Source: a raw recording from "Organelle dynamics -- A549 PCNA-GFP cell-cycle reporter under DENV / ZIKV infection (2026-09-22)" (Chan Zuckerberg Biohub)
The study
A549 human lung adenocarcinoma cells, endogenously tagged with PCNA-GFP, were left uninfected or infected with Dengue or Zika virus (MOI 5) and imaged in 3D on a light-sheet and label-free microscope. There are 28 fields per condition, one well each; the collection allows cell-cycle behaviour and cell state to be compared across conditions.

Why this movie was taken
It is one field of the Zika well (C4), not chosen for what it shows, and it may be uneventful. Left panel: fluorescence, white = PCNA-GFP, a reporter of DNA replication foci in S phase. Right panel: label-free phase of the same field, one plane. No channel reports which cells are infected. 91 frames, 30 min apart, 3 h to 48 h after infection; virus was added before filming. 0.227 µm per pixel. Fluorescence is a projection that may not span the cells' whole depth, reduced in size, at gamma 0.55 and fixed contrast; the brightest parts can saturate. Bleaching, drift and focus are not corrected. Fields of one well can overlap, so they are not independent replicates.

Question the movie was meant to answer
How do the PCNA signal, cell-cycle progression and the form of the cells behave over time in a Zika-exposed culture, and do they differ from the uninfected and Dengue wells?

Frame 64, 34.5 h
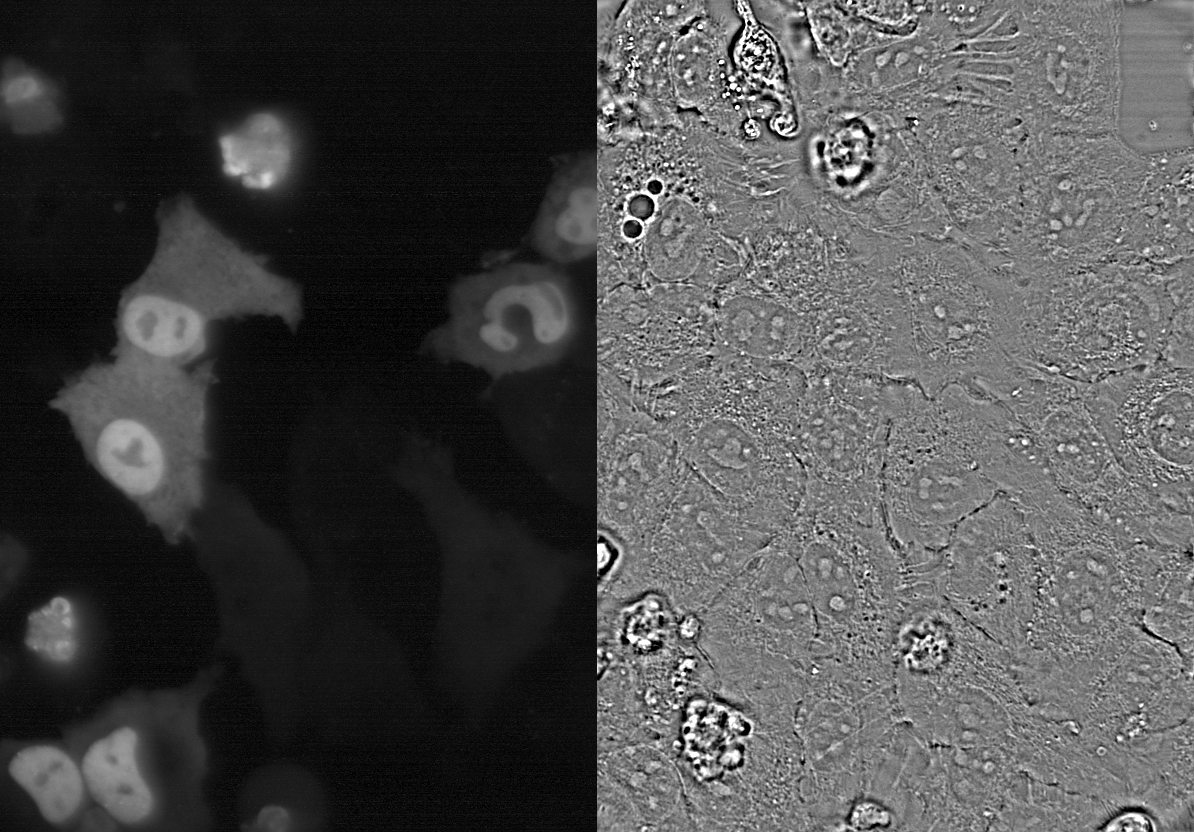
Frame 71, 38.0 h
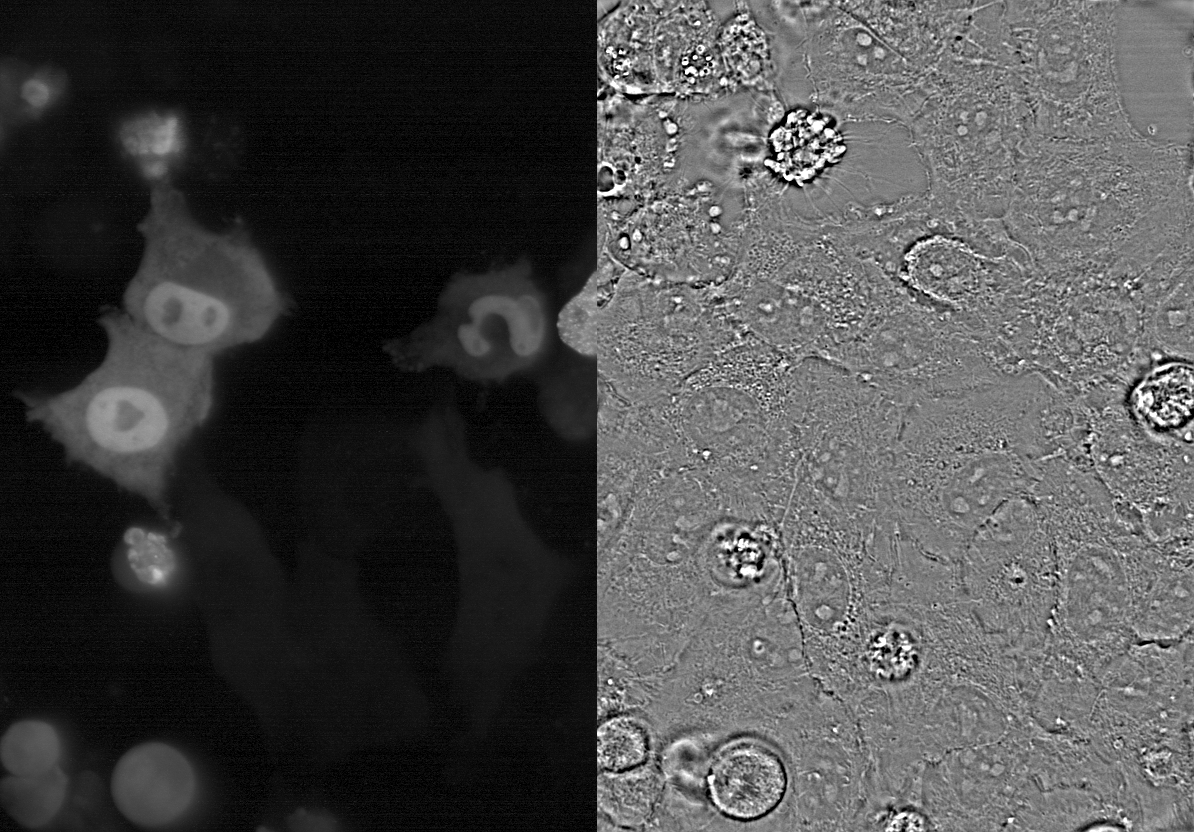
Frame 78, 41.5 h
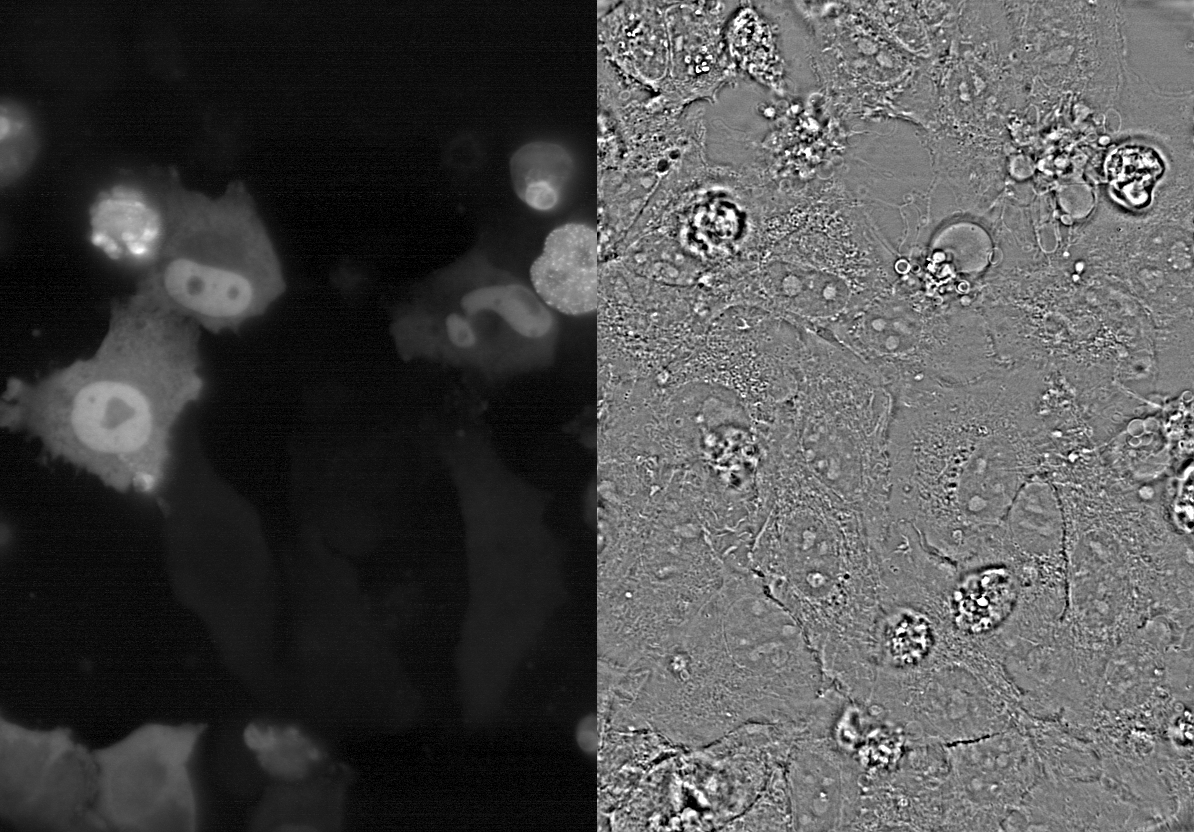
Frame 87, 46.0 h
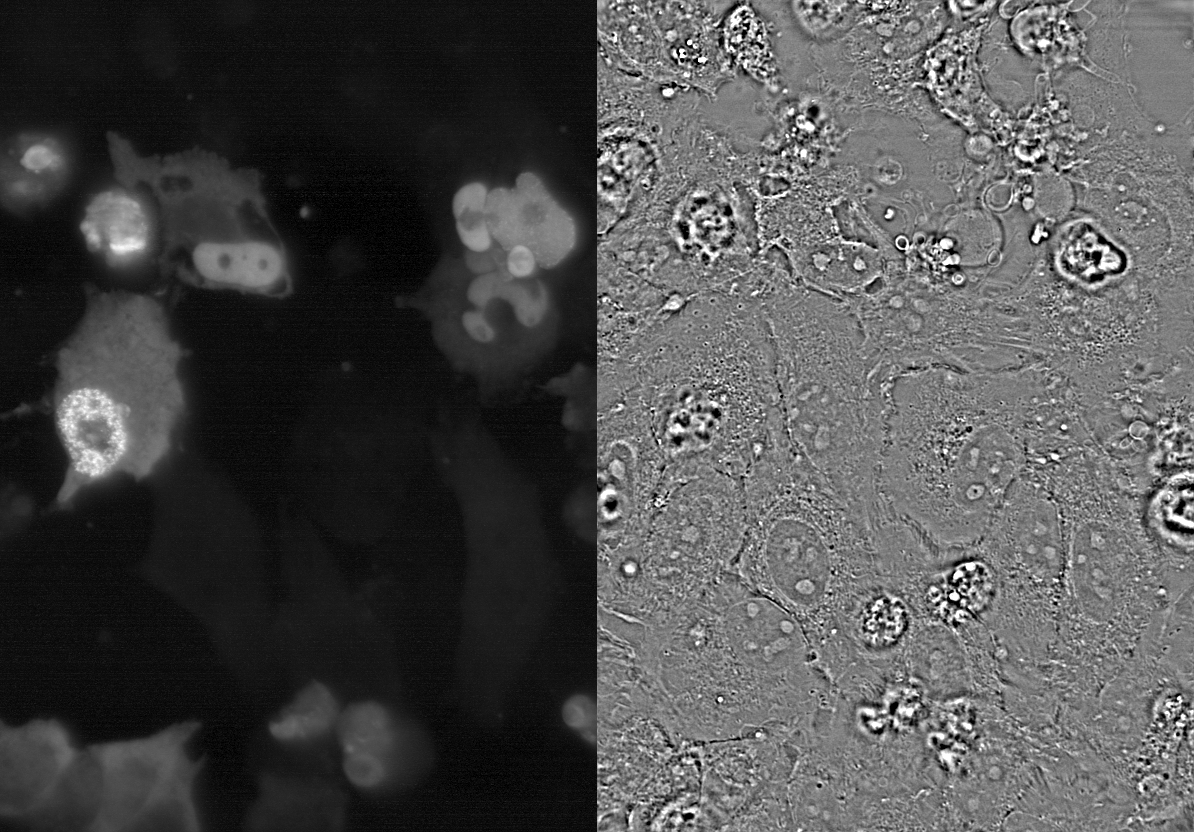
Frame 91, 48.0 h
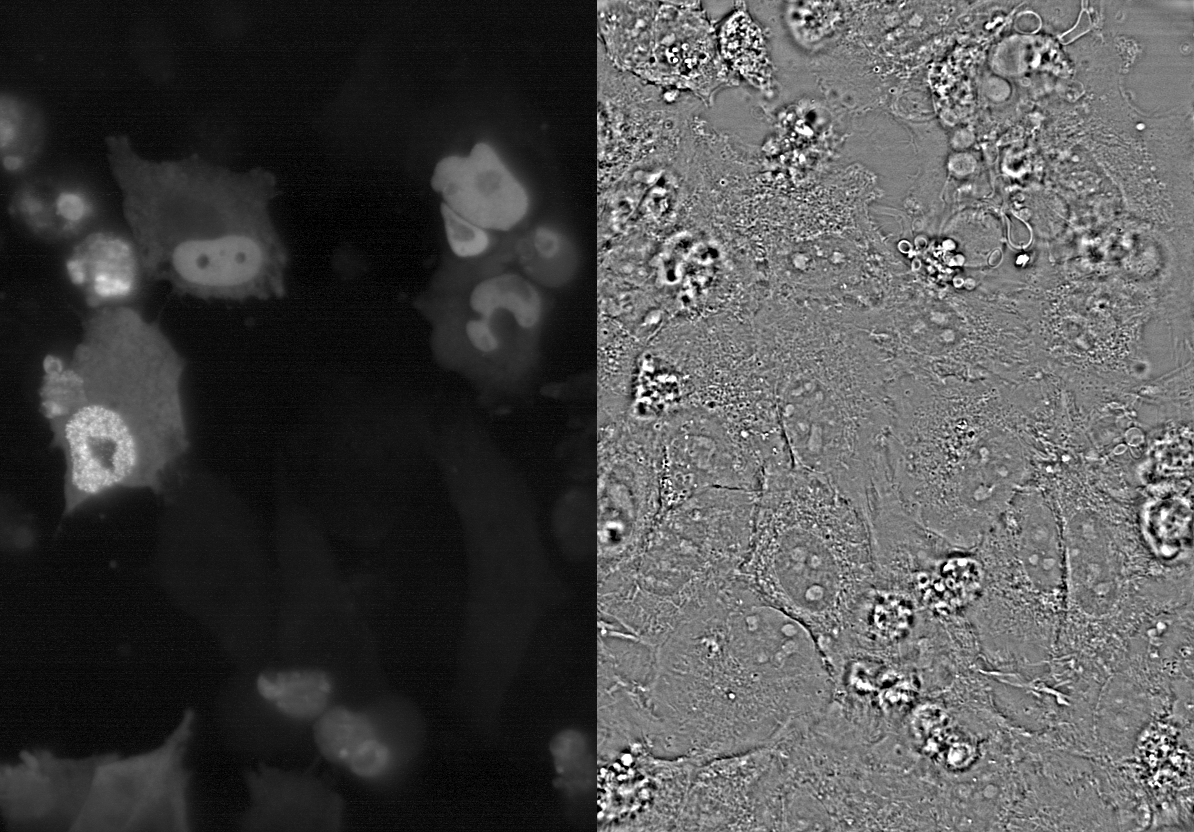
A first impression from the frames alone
Organelle-sized juxtanuclear zone excludes cytosolic PCNA while the nucleus sits against the cell edge. Seen: from about 37.5 h this cell carries a rounded, darker patch in its otherwise even PCNA-GFP cytoplasm, about as large as the nucleus and clearest at 40-46.5 h. The nucleus lies beside it, elongated and close to the opposite margin. The lower sister, similarly bright, shows no comparable patch. Established: Zika gathers remodelled ER into juxtanuclear factories, and dense membrane should exclude a freely diffusing protein. Inference: the patch could be a viral factory seen in negative contrast, so diffuse PCNA-GFP might serve as an unplanned infection readout in a film with no infection marker. A Golgi/centrosome region, a thin part of the cell or shading near the adjacent corpse are alternatives. The notes do not mention it.

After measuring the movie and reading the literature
Dark zone beside nucleus in Zika-exposed cells
In a Zika-exposed culture, a few cells show a rounded patch beside the nucleus where an otherwise evenly spread fluorescent protein is dimmer, which might be the virus's membrane factory seen as a shadow, but no viral or membrane marker was filmed to test this.

What the cause needs and lacks comes first. Calling this zone a viral factory needs an ER, dsRNA or viral marker, proof of infection, and the 3D stack; none is available here. Two automatic contrast measures and nuclear concavity also failed to separate Zika from uninfected fields.

What is seen: the upper daughter of the 14.5 h division has even cytoplasm until about 33 h. A faint smudge appears by eye at 33.5-35.5 h and becomes a distinct rounded zone beside the nucleus that lasts to 48 h. With gamma removed, every retained cytoplasmic sector around it is brighter than its centre in 8 of 8 frames, by a median of 1.17-1.52 times; at matched points in the equally exposed lower sister this holds in 1 of 9 frames. It is a partial deficit, mostly smaller than the nucleus (32-114 um2 where measured in checks, unstable), unlike the darker vacuoles or gaps at the cell edge at 44.5-46.5 h.

How general: with labels hidden I scored 6 of 21 assessable Zika crops clear, from 3 distinct cells (one here, two in C_4_0113); 0 of 6 in C_4_0034; 0 of 19 uninfected; 0 of 3 Dengue. Adding 'possible' scores makes it 8 of 21 against 3 of 19. Wells are single and crops repeat cells, so this is suggestive only. By eye, without blinding, a pair born at 17-18 h in the main field shows a zone from 18.5 h in one daughter and a nucleus curled round a dark core in the other; in field 0113 a nucleus grows concave beside the zone. Indented nuclei occur in uninfected fields too.

Could the image processing have made it? Gamma, fixed contrast and corpse glow could not, since the deficit is local, travels with the cell and survives gamma removal. The projection could: if it misses part of the depth, or the cell is thin there, the zone would look dark. Phase is smoother in the zone in 8 of 8 frames, which fits thinner cytoplasm as well as packed membrane.

Best explanation, inferred: an ER factory displacing soluble PCNA-GFP, about 60%. Published ZIKV viroplasms sit beside the nucleus and commonly bend it (PMC8699624) and measure 50-300 um2 (PMC10754076). Golgi/centrosome area, thinning and non-viral stress share the rest. The structure is known; only the negative-contrast readout was not found in print. Scoring the other fields blind, with the stack, would be the next step.

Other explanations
1) Ordinary or enlarged Golgi/centrosome region: about 18%. For: same position, present in every cell, faint shading in uninfected cells. Against: no uninfected crop was scored clear (0 of 19).
2) Local thinning or a projection-depth effect: about 12%. For: the projection may not span the cell and smoother phase in the zone (8 of 8 frames) would fit thinner cytoplasm as well as packed membrane. Against: central, next to the nucleus. Untested without the stack.
3) Stress-driven ER, lysosome or autophagic clustering not itself viral: about 9%. For: this cell loses cytoplasmic signal (0.13 to 0.05 between frames 60 and 91) and vacuolates at 44.5-46.5 h. Against: a similar zone by eye in young daughters from 18.5 h.
4) Corpse glow, bleaching or display scaling: about 1%. Contrast is local, moves with the cell, survives gamma removal and is absent in the sister.

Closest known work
Nearest: PMC8699624 (opened, passages read): ZIKV forms one large toroidal or spherical ER viroplasm beside the nucleus in 79% of infected SNB19 cells at 24 h, the nucleus typically bean-like; DENV2 does so too, more slowly. Same: place, rounded form, bent nucleus in some cells. Differs: positive ER and viral staining, another cell type.
PMC10754076 (opened, passages read): live super-resolution of perinuclear main replication compartments, 50-300 um2. Same: place and size. Differs: ER-tagged reporter, infected cells identified.
PMC13517270 (opened, passages read): NS3 alone builds a similar structure at centrosome and Golgi.
PMC9640912 (opened, passages read): engineered live DENV reporter with ER expansion.
PMC8435300: abstract only, ZIKV factories in glioblastoma cells by electron tomography.
Left as new, if the zone is a factory: seeing it as a deficit of a soluble cytosolic reporter, not found in title/abstract searches.

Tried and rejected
Darkest-point ratio per cell: no separation; it found cell edges and gaps in all wells. Twelve-sector enclosure of preselected candidates: no separation; uninfected candidates gave minima of 1.28-1.39, like several Zika ones, partly because nuclei fill sectors. Basin detector: also nominates nucleoli, gaps and a dim uninfected cell's nucleus and vacuole, so its counts were not used. Nuclear solidity: no separation between Zika and uninfected. Label-hidden crops: 6 positives are 3 cells, crops repeat cells, sampling was automatic, and the scorer had already seen the movies in overview, so the scoring was not truly blind.

